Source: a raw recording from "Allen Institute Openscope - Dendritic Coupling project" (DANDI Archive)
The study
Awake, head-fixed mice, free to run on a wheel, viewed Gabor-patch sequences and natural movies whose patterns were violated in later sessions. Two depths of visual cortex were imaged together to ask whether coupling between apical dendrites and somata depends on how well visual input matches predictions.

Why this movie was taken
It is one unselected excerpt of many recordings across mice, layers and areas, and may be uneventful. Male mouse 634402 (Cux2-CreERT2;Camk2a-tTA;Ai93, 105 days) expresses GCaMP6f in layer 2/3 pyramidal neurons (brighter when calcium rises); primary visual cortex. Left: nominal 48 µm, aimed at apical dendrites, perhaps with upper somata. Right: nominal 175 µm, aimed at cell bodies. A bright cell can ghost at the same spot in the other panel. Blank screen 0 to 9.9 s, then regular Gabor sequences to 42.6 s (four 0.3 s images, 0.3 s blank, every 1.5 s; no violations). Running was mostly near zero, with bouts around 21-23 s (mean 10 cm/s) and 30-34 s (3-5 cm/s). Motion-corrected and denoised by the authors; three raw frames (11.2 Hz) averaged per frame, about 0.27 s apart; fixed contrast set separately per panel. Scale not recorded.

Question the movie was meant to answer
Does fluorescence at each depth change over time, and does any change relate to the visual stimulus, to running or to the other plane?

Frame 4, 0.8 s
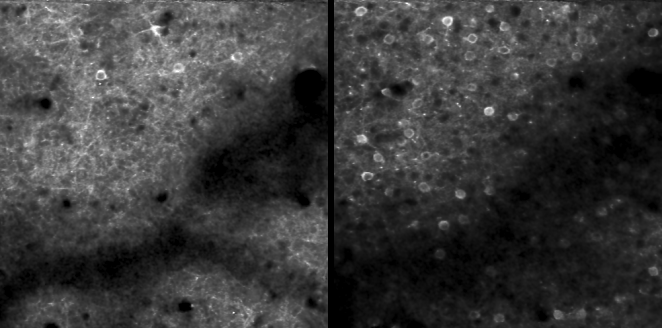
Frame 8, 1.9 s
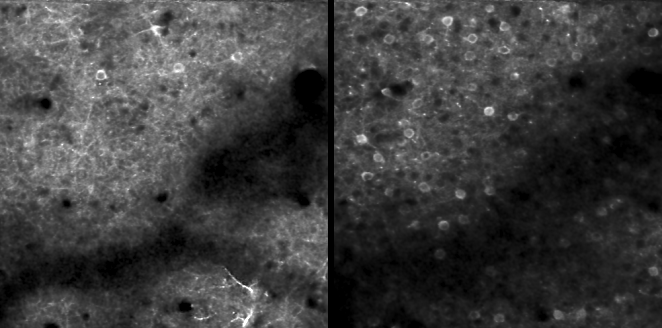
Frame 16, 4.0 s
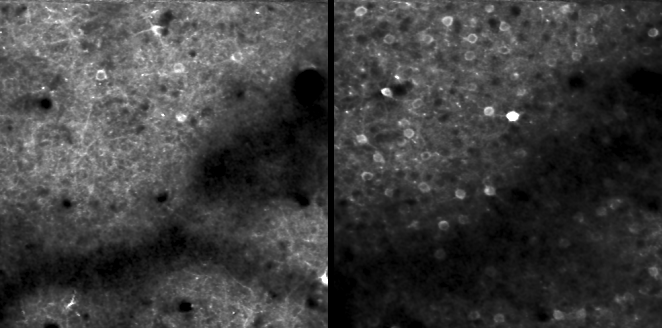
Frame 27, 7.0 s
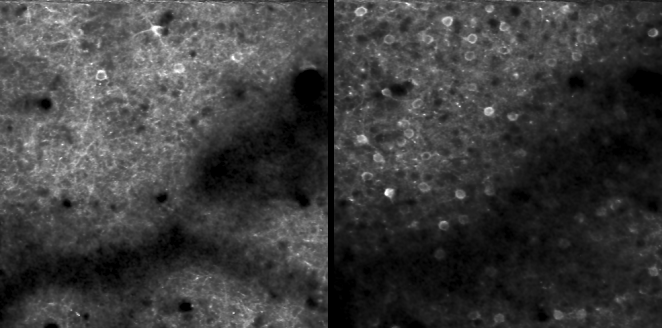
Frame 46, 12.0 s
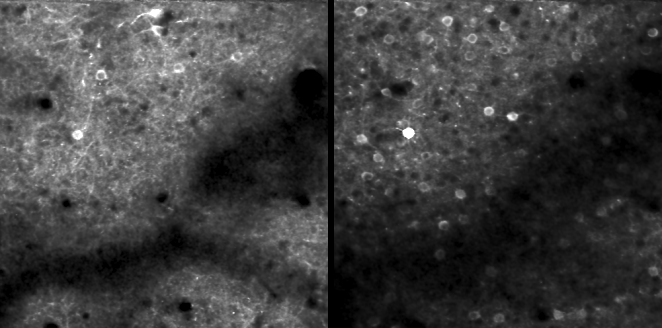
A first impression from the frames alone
Layer 2/3 cells seem to replay a slow activation order about 20 s later, first under the blank screen and then during Gabors. Several recurrences in the notes share one lag and keep their order. First pass: lateral-edge soma (0.3 s), superficial arbor with central soma (1.9-2.1 s), shadow-margin soma (4.8 s), dim lower soma (7.0 s), soma at 8.3 s, cell beyond the vessel shadow (9.6 s), first burst cell (10.4-10.7 s). Second pass, same positions: about 19.5, 21.7-22.2, 24.6, 26.8-27.3, 29.4, 29.4-29.7 and 31.3-31.6 s. Lags are about 19-21 s. The edge-then-upper pair at 20.6-21.4 s also returns at 40.4-41.2 s. Gabors cannot set this timing because the first pass is mostly on a blank screen. Inference: an infra-slow recurrent or state-driven sequence. Chance and post hoc selection are serious alternatives: the events at 4.0, 12.0, 16.3 and 18.2 s have no 20 s repeat, some cells fire at other times, and there is only about one full repeat.

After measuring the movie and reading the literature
Visual cortex cells re-fire about 20 seconds later
In one 43-second clip from one mouse, 10 of 21 cell activations in the first 11.5 seconds (9 cells) came back about 20 seconds later, against 1.6 expected by chance, but 0 of the next 23 did, so this is a single repeat whose cause is unknown and which may still be chance.

What cannot be settled comes first. One full repeat exists, the session and pupil are unavailable, and no like-for-like clip was offered. The test of continuation came out against a running sequence: of 23 events between 11.5 and 21.3 s, none returned 20 s later.

What is seen is still odd. Layer 2/3 pyramidal cells in awake visual cortex fire sparsely, yet 10 of 21 somatic-plane activations in the first 11.5 s, in nine ROIs, came back after 20.2 +/- 0.5 s; 1.6 were expected. They run from a left-edge soma (0.3 then 19.5 s) to a bursting cell (10.7 then 31.6 s). The superficial arbor did likewise, then fired again at 26.2 s.

Across all detected cells, same-cell pairs near 20 s number 10 against 2.35 with identities permuted, corrected for scanning lags (p = 0.005). Keeping co-firing groups intact gives 0.011-0.023; 29 of 36 detector settings stay below 0.05. Against this, a threshold-free version gives 0.146 and 0.076, dropping one co-firing group gives 0.075, and order across all cells active in both windows is not significant (rho 0.27, p = 0.21). The left panel fails once groups are kept intact or crosstalk is removed.

The processing is unlikely to have made it. Three-frame averaging blurs only 0.27 s, and denoising is not expected to link frames 20 s apart (inference). Background is unremarkable at this lag and amplitudes differ between passes, so footage is not repeated. Excerpting is the real concern: 43 s permits only one repeat and one chosen window, and picking the pattern by eye is not corrected by a lag scan.

None of five other clips shows it. Implanted repeats prove the test could see one in the two LM clips and mostly in the other V1 layer 2/3 clip, but not in the PM clip.

Causes are untested. Gabors did not time it: the first pass is mostly on a blank screen and second-pass onsets ignore Gabor phase (n = 10). A shared state might: movements at 2-4 and 21-23 s are 19 s apart, and forebrain cascades with fixed cell order run with or without stimuli, but at 3-10 s intervals (PMC12021030). Minute-scale sequences were sought in visual cortex and not found (PMC10781645). I give chance plus selection 50%, state 25%, an intrinsic sequence 15% (inference). If not chance, the new part is a 20 s cell-specific recurrence spanning blank and Gabors.

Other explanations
1. Arousal- or movement-locked recruitment, about 25%. For: caption running of 1 cm/s at 2.1-4.2 s and 10 cm/s near 21-23 s, about 19 s apart; a probable registration shift at 19.0-20.1 s as pass two starts; arousal-linked cascades with fixed cell order, similar with and without visual stimulation (PMC12021030). Against: no edge-band counterpart at 0 s; the first cell (0.3 s) precedes the early movement; the 29-34 s bout starts no third pass; published cascades last 5.6 s and are lost in running. Untested: pupil and fine-scale running are not available here.
2. Intrinsic slow sequence, about 15%. For: it spans blank and Gabor epochs, lag SD 0.5 s. Against: 0 of 23 continuation; such sequences were looked for and not found in visual cortex (PMC10781645). Untested: needs the full session.
3. Independent cell-intrinsic 20 s rhythms, about 4%. Against: 0 of 23 later returns.
4. Gabor timing, about 3%. Against: first pass mostly on a blank screen; second-pass onsets show no Gabor phase preference (n=10, Rayleigh p 0.96; all 58 Gabor-epoch onsets p 0.93). Orientation-specific drive in pass two is untested.
5. Artefact of splicing, denoising, averaging, excerpting or crosstalk, about 3%. Against: checks.

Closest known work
Nearest opened: PMC12021030 (passages): forebrain spiking cascades including V1, fixed cell order, similar with or without visual stimulation. Differs: cascades 5.6+-1.6 s, 3-10 s intervals, many cycles, brain-wide electrodes, abolished by running.
PMC10781645 (passages opened): minute-scale oscillatory sequences in entorhinal cortex by calcium imaging; not seen in visual cortex (19 sessions, 3 mice). Differs: many cycles and nearly all cells, versus one repeat in 9 ROIs here.
PMC8376248 (abstract only): stable layer 2/3 V1 ensembles; the abstract gives no fixed recurrence interval.
PMC6458908 (abstract only): infraslow cortical spiking and arousal.
PMC3689151 (abstract only): repeating sequences in hippocampal slices, millisecond precision.
Left as new, if not chance: a roughly 11 s cell-specific pattern in layer 2/3 V1 recurring once after 20 s across a blank-to-Gabor change.

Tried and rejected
Order over all cells: not significant. Left panel after removing crosstalk-like ROIs: 1 of 8 first-pass events returns. Continuation after pass two: 0 of 23. Lag 20 s in five other movies: none, with power measured by implanting copies. Gabor phase locking: none. Repeated-footage check: a first version gave correlation 0.094 in a window that appeared to include active cells and was discarded; the cell-free version is unremarkable. Other literature searches gave nothing closer.

